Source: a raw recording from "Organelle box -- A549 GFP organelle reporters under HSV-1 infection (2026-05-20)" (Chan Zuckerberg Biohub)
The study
Live human lung adenocarcinoma cells (A549), each well carrying one GFP-tagged organelle marker, were left uninfected or given mCherry-tagged herpes simplex virus 1 (HSV-1) at MOI 3 and imaged on a spinning-disk confocal.

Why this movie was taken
It is one of 16 infected fields for this marker; 9 uninfected fields from well D3 are the control. The collection covers eight markers as a general record of organelles during infection; this field was not chosen for any event. Top left: GFP-COG8, a Golgi marker, as a maximum projection that may not span the whole cell depth. Top right: label-free phase reconstructed from brightfield, one plane. Bottom left: viral mCherry, which fills infected cells, one plane. Bottom right: Hoechst (DNA), one plane. Eight frames, at 0, 3, 6, 9, 12, 15, 18 and 21 h after virus was added; 0.349 µm per pixel. Cells can move, divide or detach unseen between frames. Fluorescence is shown at fixed contrast with gamma 0.7, and the brightest parts can saturate. Bleaching, drift and focus are uncorrected. Fields of one well may overlap and are not independent replicates.

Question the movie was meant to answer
Do the COG8 signal, cell shape, nuclear DNA and viral mCherry change over 21 h after virus is added, and if so, when and in which cells?

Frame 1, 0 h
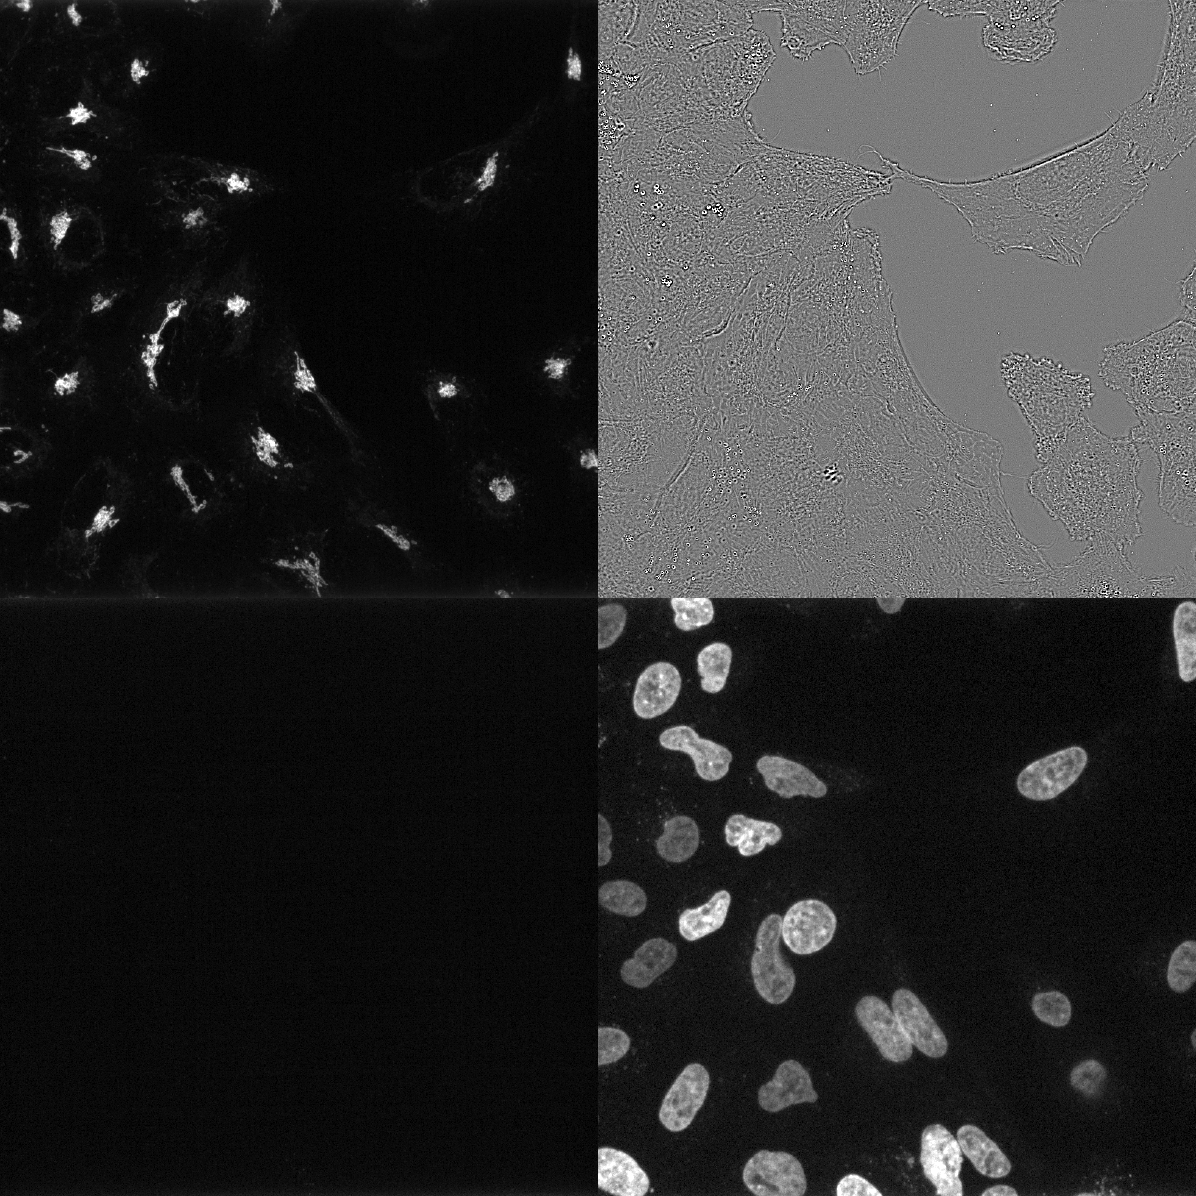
These A549 cells carry GFP on COG8, a subunit of the conserved oligomeric Golgi complex, which tethers vesicles returning resident enzymes to earlier Golgi cisternae. In other work, microtubules and dynein gather the Golgi stacks into a ribbon near the centrosome. HSV-1 delivers its genome to the nucleus, where viral transcription, replication and capsid assembly can reorganise host chromatin. Capsids later acquire their final envelope from trans-Golgi or endosomal membranes, and Golgi dispersal is known from other infected cells. The experiment asks whether, and in which cells, Golgi, DNA and shape changes accompany viral mCherry expression.

At 0 h the cells look uninfected. Viral mCherry is at background everywhere, as expected before viral genes have been expressed, though this cannot show whether particles have already bound. COG8 sits in one compact juxtanuclear cluster in most cells, with a few drawn out into ribbons along the nucleus; faint signal around some nuclei is probably a cytosolic or peripheral vesicle pool. The cells are flat and well attached, forming a near-continuous sheet beside open gaps with a few more granular cells. The nuclei keep textured interphase chromatin, and their oval, bent and lobed shapes are therefore baseline variation rather than an infection effect.

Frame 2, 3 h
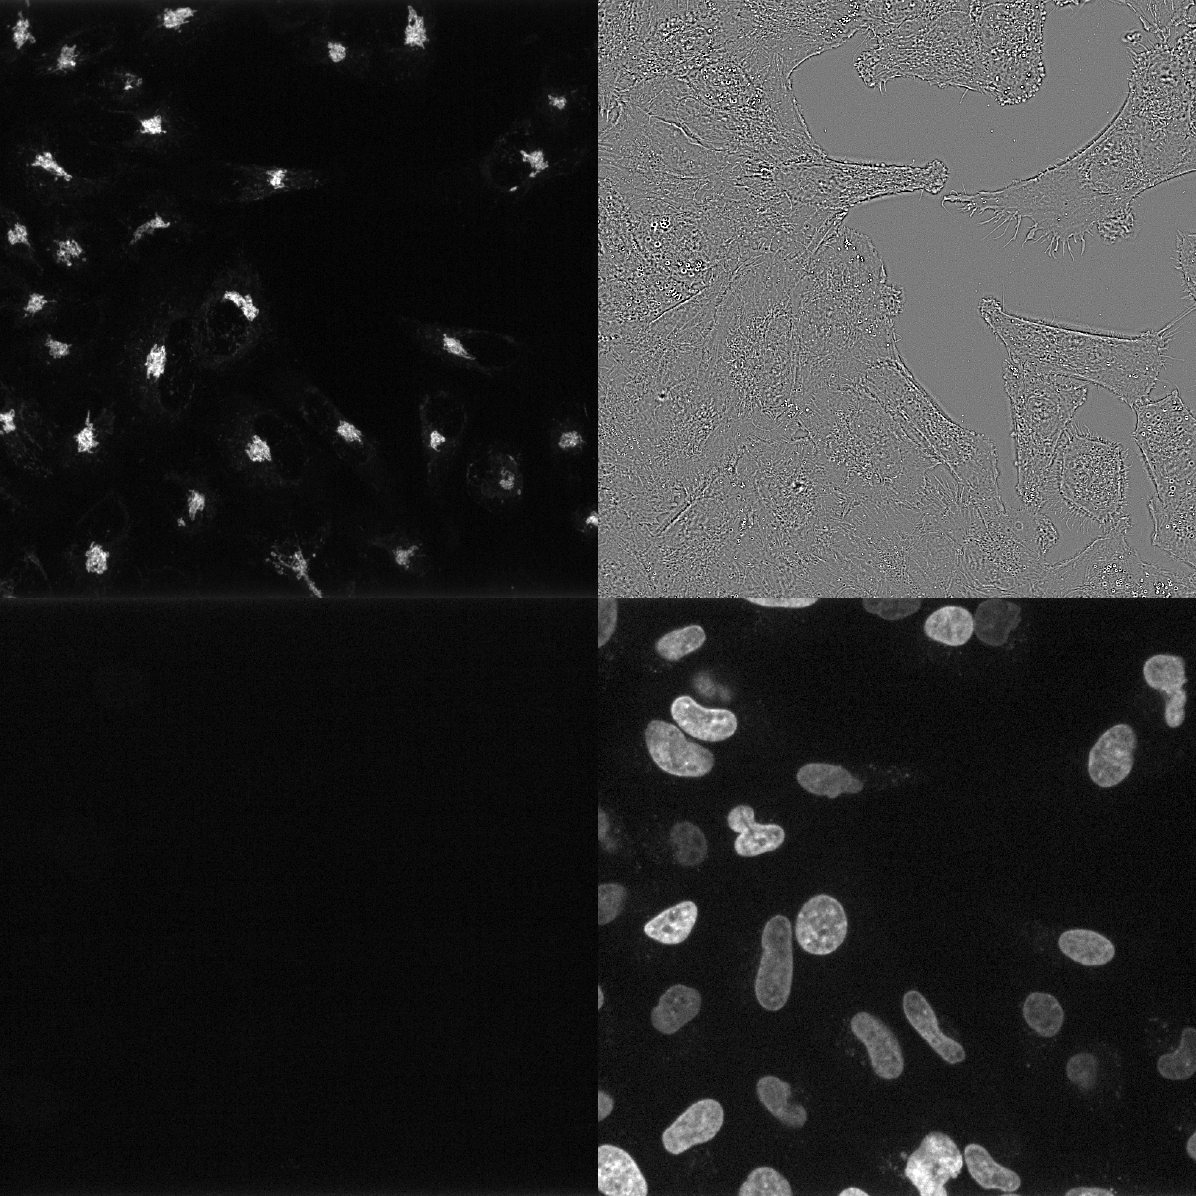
Viral expression is only just becoming detectable: three cells along the left side of the sheet carry mCherry barely above background, and every other cell is still negative. In other work, mCherry onset at MOI 5 varied by more than 3 h between cells (PMC5671993), so entry and immediate-early transcription may already be under way where no reporter has accumulated or matured.

Around the gaps, cells extend spread processes, and the one beside the central gap trails thin fibres from its lower edge, probably retraction fibres left as that edge withdrew. Actomyosin tension during this movement probably also reshapes the nuclei, as one lobed nucleus narrows to a waist and a formerly paired one becomes pinched, while both keep their chromatin texture.

COG8 stays juxtanuclear. The long ribbon beside the bent nucleus has contracted into a compact cluster, whereas its neighbour's cluster has spread into a curved cap. The uppermost of the three mCherry cells has a small, dim, loose COG8 cluster. One isolated mCherry-negative cell at lower right has also become dimmer and looser, which cannot yet be attributed to infection.

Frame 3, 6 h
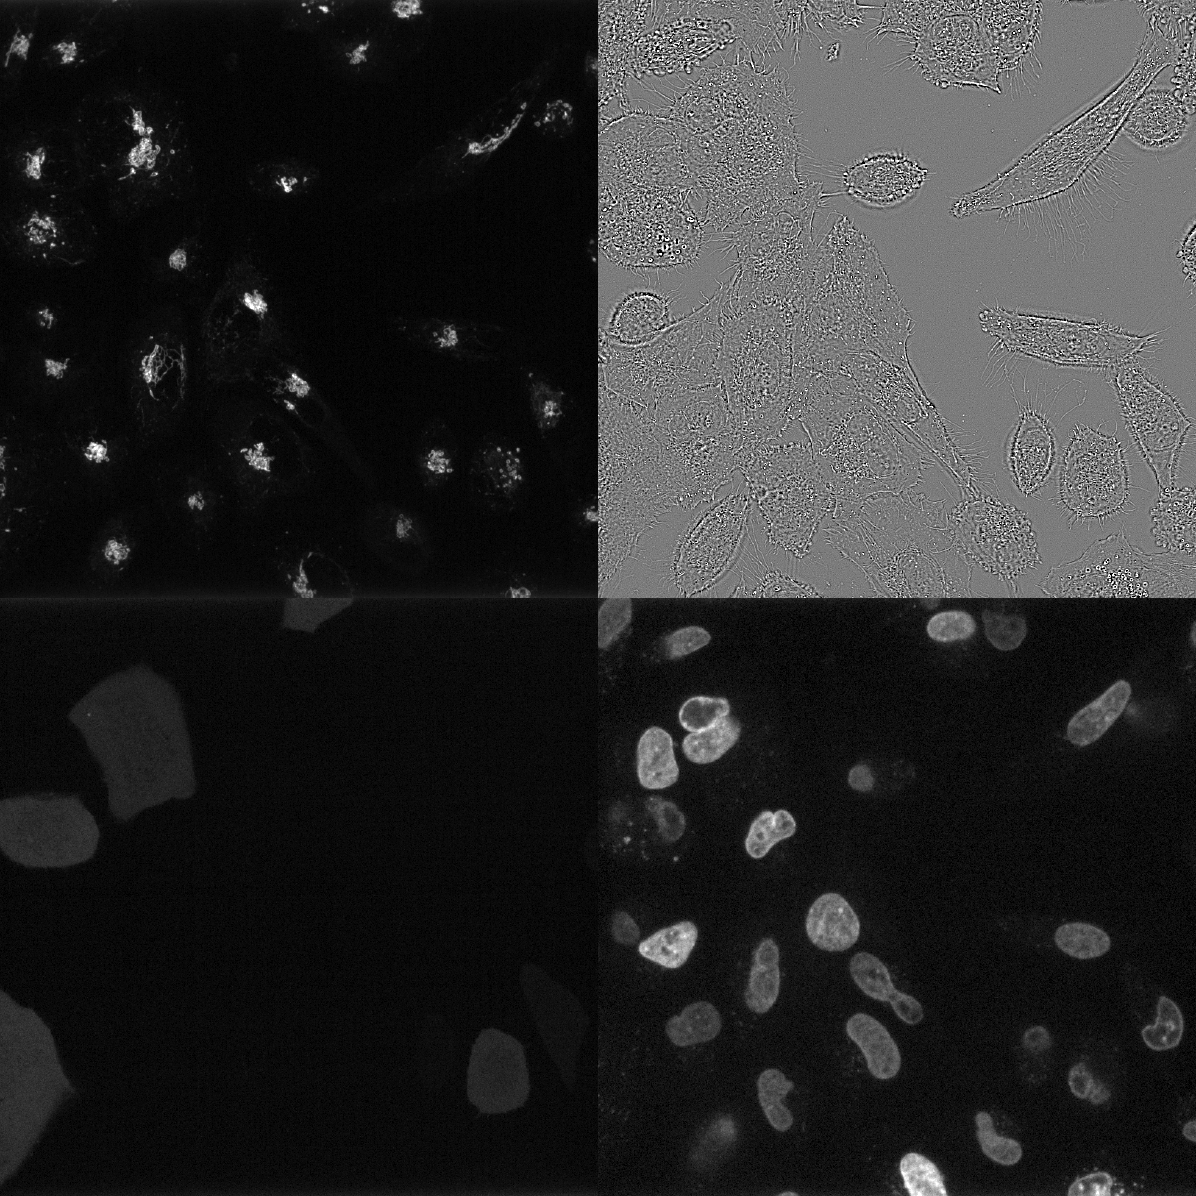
Viral gene expression has now clearly risen in a minority of cells: mCherry fills about five, with two fainter beside the lower-right infected cell. This spread in timing probably reflects unequal genome doses and start times.

In several expressing cells the Golgi ribbon is loosening, with COG8 puncta around looser clusters. One is the isolated cell flagged at 3 h, so its early loosening may have been an infection effect after all. Some of their nuclei show Hoechst pushed to the rim around a dim interior, probably because growing viral replication compartments displace chromatin, although a single plane could exaggerate this.

The large upper-left infected cell holds two touching nuclei in one evenly labelled cytoplasm, one hollowed and one still textured, beside a two-lobed COG8 mass. At 3 h a small mCherry cell and an unlabelled neighbour, each with its own COG8 cluster, lay there, so they have probably fused, although one cell spreading over the other would look similar.

Cells around the gaps have contracted or rounded, leaving radial retraction fibres. Many lack mCherry, including a rounded one with scattered COG8 at upper right and a central-group cell whose ribbon has unravelled into thin tubules, so either early viral effects precede detectable reporter or they have another cause.

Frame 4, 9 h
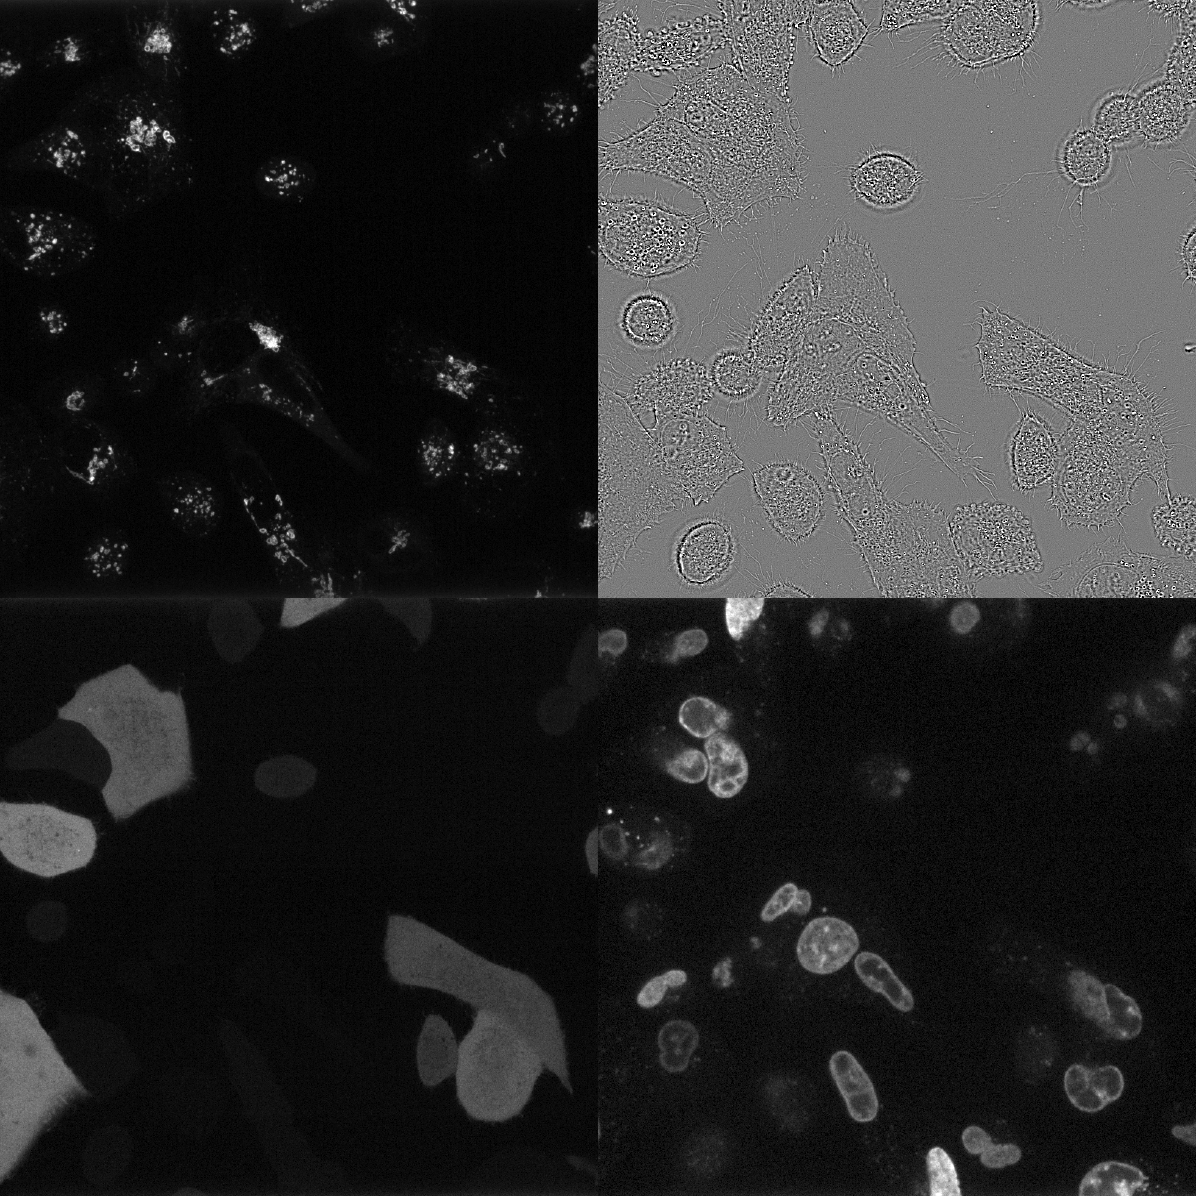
The infection is spreading through its expression stage, and Golgi breakup is now common. The first mCherry cells have brightened strongly, and many more show faint signal. Two are the contracted cell in the central gap and the rounded upper-right cell with scattered COG8, so contraction or Golgi loosening probably preceded detectable reporter in them.

COG8 is scattered as puncta in most expressing cells; a large cell in the central group without clear mCherry keeps a compact cluster and textured chromatin. Its neighbour's elongated nucleus is hollowed despite little mCherry, while the upper-left infected cell's second nucleus now has several dim compartments, consistent with expanding replication compartments.

At lower right, an unlabelled elongated cell and its faintly expressing neighbour now share nearly even mCherry, adjacent nuclei and one loose Golgi field, and no boundary is visible between them. They have very probably fused, perhaps through viral glycoproteins.

At upper right, the long mCherry-negative cell and its single elongated nucleus are replaced by two touching rounded cells with several small nuclei and little COG8. It has probably divided, possibly with chromosome missegregation, since mitosis rounds cells and disperses the Golgi; contraction beside an incoming cell remains possible.

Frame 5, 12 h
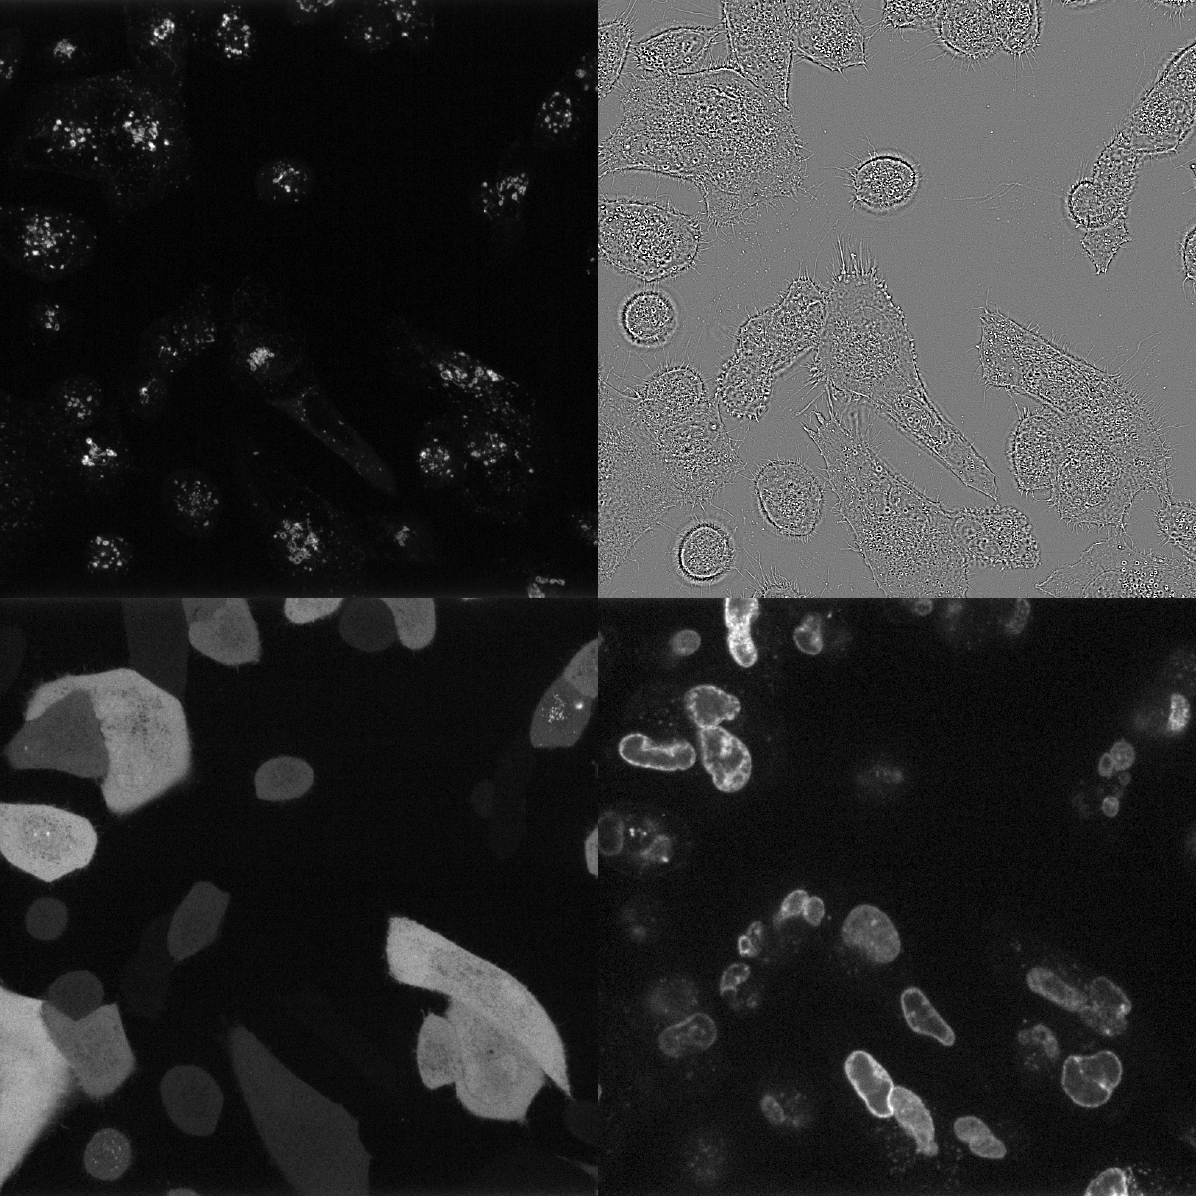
Infection has now reached most cells at very different stages, with the first expressers still accumulating mCherry while a second wave brightens. In the large upper-left cell, the COG8 cluster has broken into puncta. Its neighbour, now moderately bright, has an elongated nucleus with Hoechst along the rim, and more nuclei share this pattern, probably as replication compartments push chromatin outward. The lower-right lobed nucleus has rounded into one large outline with a partial septum.

At upper right, one of the two small rounded cells has probably spread into a narrow cell containing several separate small round nuclei, while the other stays round. Both are faintly mCherry-positive and now carry many bright COG8 puncta where little was visible before, consistent with Golgi membranes reassembling after division but not rejoining into a ribbon. A rounded cell beside the central group has apparently spread again too, so rounding is not terminal. The infected cell above the narrow one has a cluster of bright mCherry puncta, perhaps reporter surviving in lysosomes.

Nearly even mCherry around two nuclei still supports fusion in the elongated lower-right cell, but sharp intensity steps at its neighbour and in the upper-left pair argue against wider fusion. The large central cell still lacks clear mCherry, yet its COG8 has dimmed and its chromatin looks smoother; early infection or a focus change could explain this.

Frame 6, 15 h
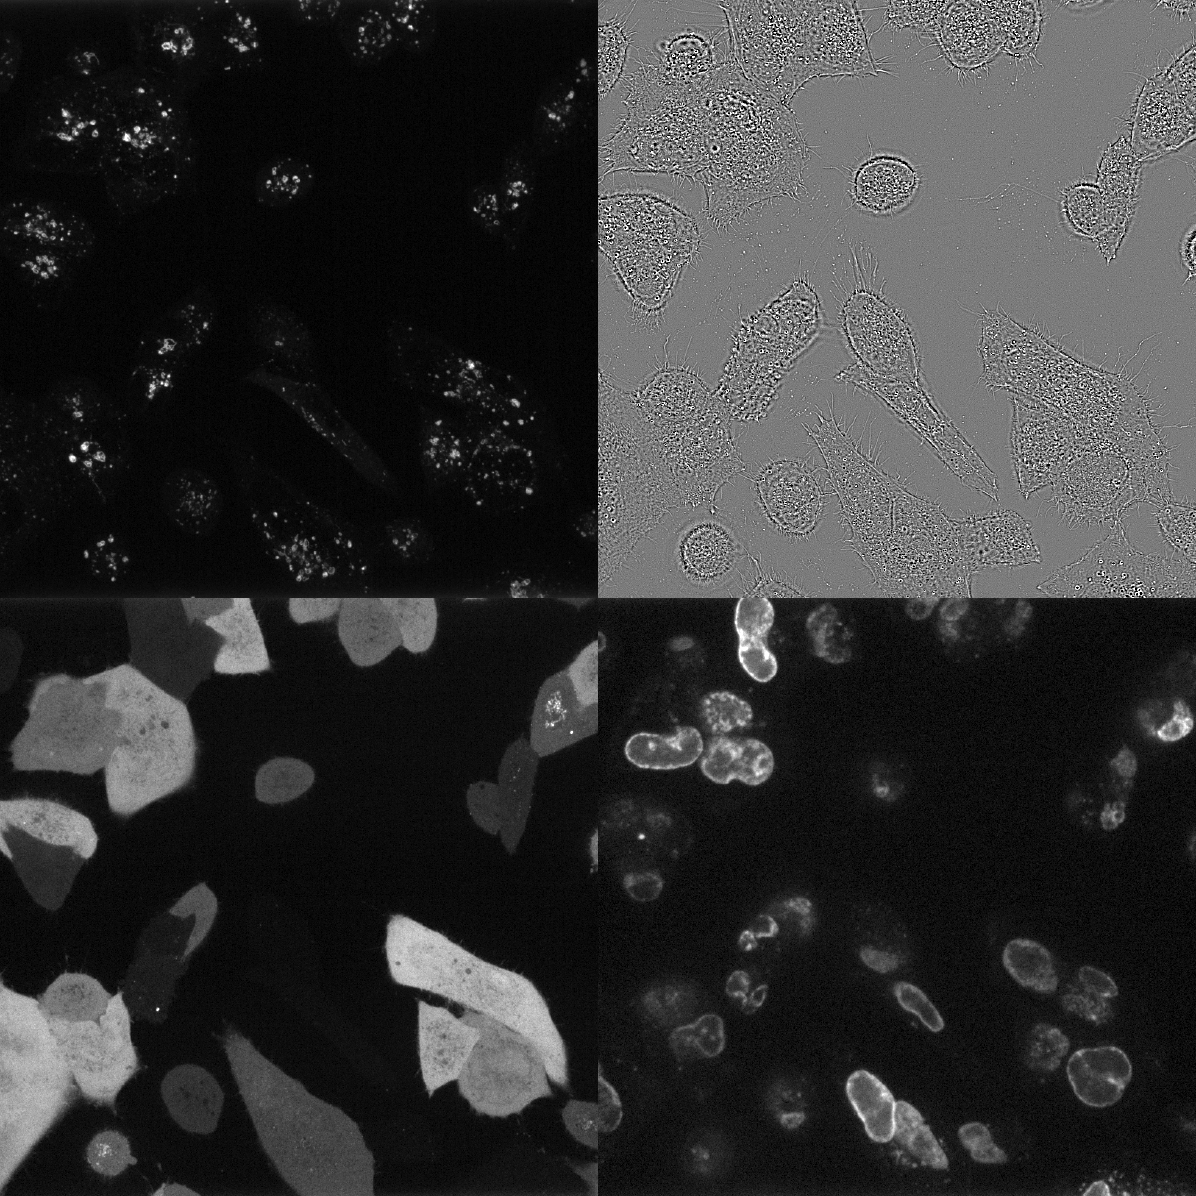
Virus-driven remodelling now seems to have reached the large central cell, although its mCherry is only just above background. It has drawn in from a broad sheet to an oval trailing retraction fibres, and its compact COG8 cluster has dispersed to a weak haze. That favours early infection over the focus change I considered at 12 h, though reporter-independent stress remains possible. A small mCherry-negative cell at upper left has also rounded up.

At the left edge, the small rounded infected cell has apparently spread and pushed against the bright first-wave cell, which is now reduced to a crescent in this plane while a dimmer wedge occupies part of its former area. COG8 shows two separate groups there, so these are two overlapping cells, not one that has lost reporter.

The second wave keeps accumulating mCherry, notably in the upper-left neighbour, the lower-left group and the upper-right pair. Sharp intensity steps between touching cells still argue against wider fusion. Several bright cells contain round, mCherry-excluding bodies, probably swollen vacuoles or endosomes. COG8 remains in scattered, often coarser puncta, with no ribbon reassembly.

In the upper-left cell's two nuclei, chromatin is clumped around dim spaces, consistent with enlarging replication compartments. Rounding still looks reversible: the small lower-right infected cell has flattened into an angular shape.

